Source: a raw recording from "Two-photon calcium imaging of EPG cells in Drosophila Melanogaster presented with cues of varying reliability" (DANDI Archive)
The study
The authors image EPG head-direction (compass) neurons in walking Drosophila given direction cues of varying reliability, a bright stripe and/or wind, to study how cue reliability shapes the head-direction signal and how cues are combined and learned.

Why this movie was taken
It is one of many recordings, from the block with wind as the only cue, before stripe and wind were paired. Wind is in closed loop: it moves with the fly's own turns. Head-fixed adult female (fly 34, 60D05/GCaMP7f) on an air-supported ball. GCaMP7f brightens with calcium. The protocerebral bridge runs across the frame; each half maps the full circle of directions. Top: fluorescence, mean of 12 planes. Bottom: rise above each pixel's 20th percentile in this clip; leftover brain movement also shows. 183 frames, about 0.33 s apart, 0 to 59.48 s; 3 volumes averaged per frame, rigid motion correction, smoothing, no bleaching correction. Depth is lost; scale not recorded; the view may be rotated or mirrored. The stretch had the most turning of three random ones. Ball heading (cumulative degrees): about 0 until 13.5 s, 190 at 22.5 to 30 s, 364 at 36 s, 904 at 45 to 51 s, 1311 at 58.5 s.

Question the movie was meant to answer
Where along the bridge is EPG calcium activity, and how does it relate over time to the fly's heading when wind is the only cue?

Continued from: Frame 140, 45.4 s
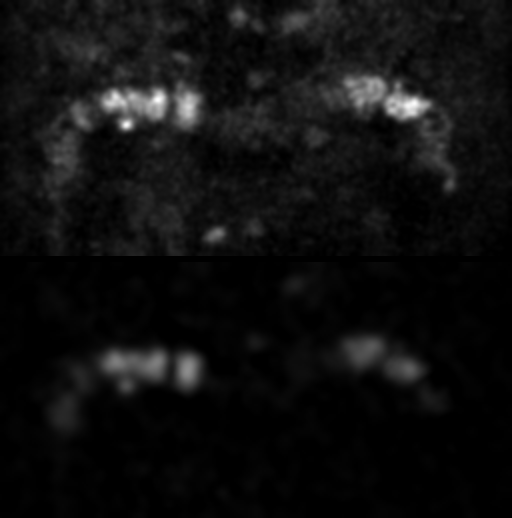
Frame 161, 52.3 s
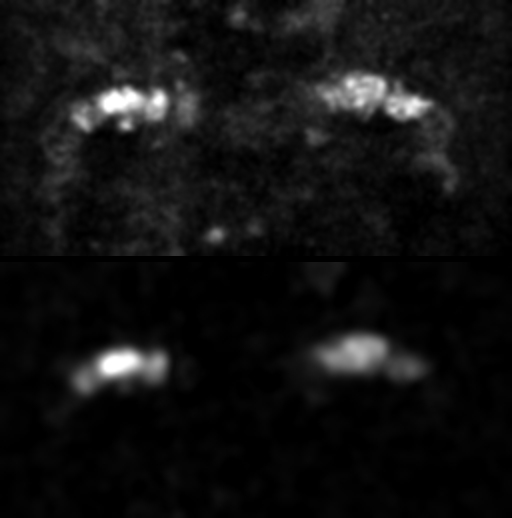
The EPG compass slips past its resting site while the fly stands still at 904 degrees, then flattens and rebuilds at the outward position. By 46.4 s the innermost lateral neighbour of one half and the glomeruli beside the other half's arm fall silent, and the other lateral neighbours are weak. The first half's descending arm instead fires about as strongly as when the bump was at its outward limit, with lower calcium in the old medial glomerulus, at the end of the other half's arm and toward its midline. These sites look faint partly because the arms are always dim. The ends of the map meet on the ring, so this fits one broad bump across that junction, just beyond rest, though two weak sites are possible because the first half's arm was never quite silent before. The innermost glomeruli, which would mark its centre, give almost no signal here.

From about 47 to 51 s no place clearly wins. Recurrent excitation probably drops at rest, and inhibition with it. From 49.0 s the outer lateral neighbours and the other half's more medial glomeruli slowly regain calcium. By 52.3 s they surge and the old medial glomerulus falls near baseline, matching the turn that begins after 51 s, with walking probably boosting activity.

My 45.4 s suggestion of a return to the roughly 190-degree site is weakened: the bump never settled there, which argues against both strong wind anchoring and simple drift to a favoured site.

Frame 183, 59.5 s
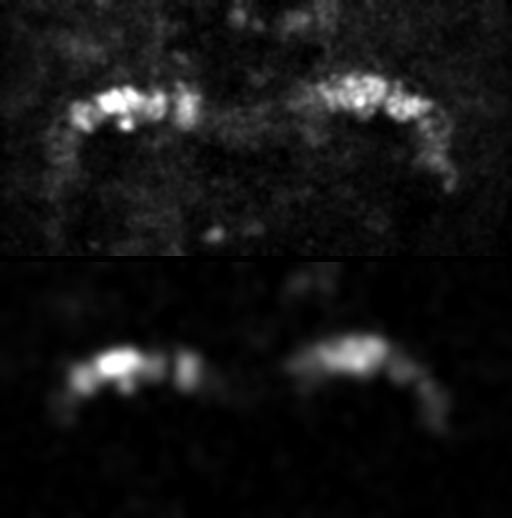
The EPG compass keeps its main bump at the outward position but swings back and forth around it, then ends broad and partly split. By 54.6 s the outermost lateral site strengthens and the medial glomerulus, briefly active at 53.6 s, is silent. By 55.9 s the innermost lateral neighbour brightens instead and the outermost site is weak. At 56.5 s the bump swings outward again, with the outermost site strong, activity toward the midline in the other half and its arm-side glomeruli silent. By 57.2 s it is back, the arm-side glomeruli refilled. Each swing is about one glomerulus and is matched in both halves.

At 59.5 s, as at 53.6 s, the medial glomerulus fires while the neighbour between it and the peak dims, and the other half's descending arm brightens past a dimmer site. That is not a simple slide; weakened inhibition permitting a second bump is one possibility.

Ball heading climbs steadily meanwhile, from 988 degrees at 52.5 s to 1311 at 58.5 s, almost a full turn at about 40 to 75 degrees per second. At that pace a circuit would last several seconds, yet the lateral neighbours stay bright throughout, so a complete circuit hidden by frame averaging is unlikely. Similar bump positions near 364 and 1311 degrees (4 and 231 on the circle) likewise give no evidence of a stable wind-anchored offset.

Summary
EPG neurons encode heading as a bump of activity, held by recurrent excitation and inhibition, pushed by turning signals and anchored by cues (known from other work). Because each bridge half maps the whole circle, one bump appears as two matched sites. Until 13.4 s, calcium stayed in a medial glomerulus of one half and the descending arm of the other. At 14.7 s the bump spread outward, meaning into the medial glomerulus's lateral neighbours and, in the other half, toward the midline. It returned by 16.3 s, moved out again (18.3 to 21.6 s), and by 24.5 s was back near rest, holding until 30.7 s. From 32.0 s it swung back and forth, settled outward at about 35 s, and reached its outward limit near 39.5 s, with further swings until 45.4 s. About 3 s after turning stopped (43.5 s), activity shifted past the resting site, probably onto the ring position where the ends of the map meet (46.4 s), and then flattened (about 47 to 51 s). It rebuilt outward from 49.0 s, surged at 52.3 s, swung by about a glomerulus and ended broad at 59.5 s. Both halves usually shifted together, as expected of one bump; PEN turning input probably drove the swings that matched turns.

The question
Partly answered. Activity sat mainly at two pairings: medial glomerulus with descending arm (0.0, 24.5 s), and lateral neighbours with the other half's more medial glomeruli (19.0, 35.3, 41.2, 59.5 s). It followed heading briefly. From 15.0 to 19.5 s the heading changed by -39, +47 and +31 degrees between samples and the bump moved in the same sense each time, by about 60 to 70 degrees of the map. It then failed: the 144-degree turn from 19.5 to 22.5 s ended with the bump sliding back, and the 540-degree turn from 36.0 to 43.5 s moved it about two glomeruli at most, back and forth. Surges still came as turning began (14.7, 32.0, 52.3 s). Nearly the same site served 0 and 190 degrees, whereas the outward site was used near 364 (4) and 1311 (231) degrees. No complete circuit appeared despite over three net turns, and turning averaged under 120 degrees per second between samples, slow enough for a circuit to be seen. Other recordings show this is not general: the bump moved with heading in this fly with a stripe, and in two other flies with wind alone (one before and one after pairing); changes in bump and heading correlated at 0.84 to 0.98, against 0.33 here. There is no windless comparison, so wind's own pull cannot be isolated, but a stable wind-anchored offset is not seen.

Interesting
1. *A favoured arc.* The clear bump used only a few neighbouring glomeruli and repeatedly slid back while the fly kept turning the other way (about 22, 33, 38 and 40 s). Uneven ring connections, weak turning input or a poorly learned wind input could trap it. Fairly sure of the pattern, unsure of the cause. Test: frame-by-frame heading, unaveraged volumes, and stripe, wind and no-cue blocks in this fly at the same imaging depth.

2. *Rest does not always preserve the bump.* It survived standing at 0, 190 and 364 degrees but at 904 degrees it slipped past rest and flattened (46.4 to 51 s), then reformed outward. Arousal or weakened recurrent excitation might explain this. Fairly sure it weakened; the innermost glomeruli are barely visible and the arms dim here, so a bump at the map's ends is underestimated. Test: fit bump amplitude against walking speed across many rests, with the whole bridge in view.

3. *Broad or split activity at 53.6 and 59.5 s.* This could be two competing headings or weakened inhibition. Low confidence: at 59.5 s the dim sites are brighter in raw fluorescence, so part of the gap reflects their higher baseline. Test: faster imaging of the ellipsoid body, where two bumps would be distinct, and silencing Δ7.

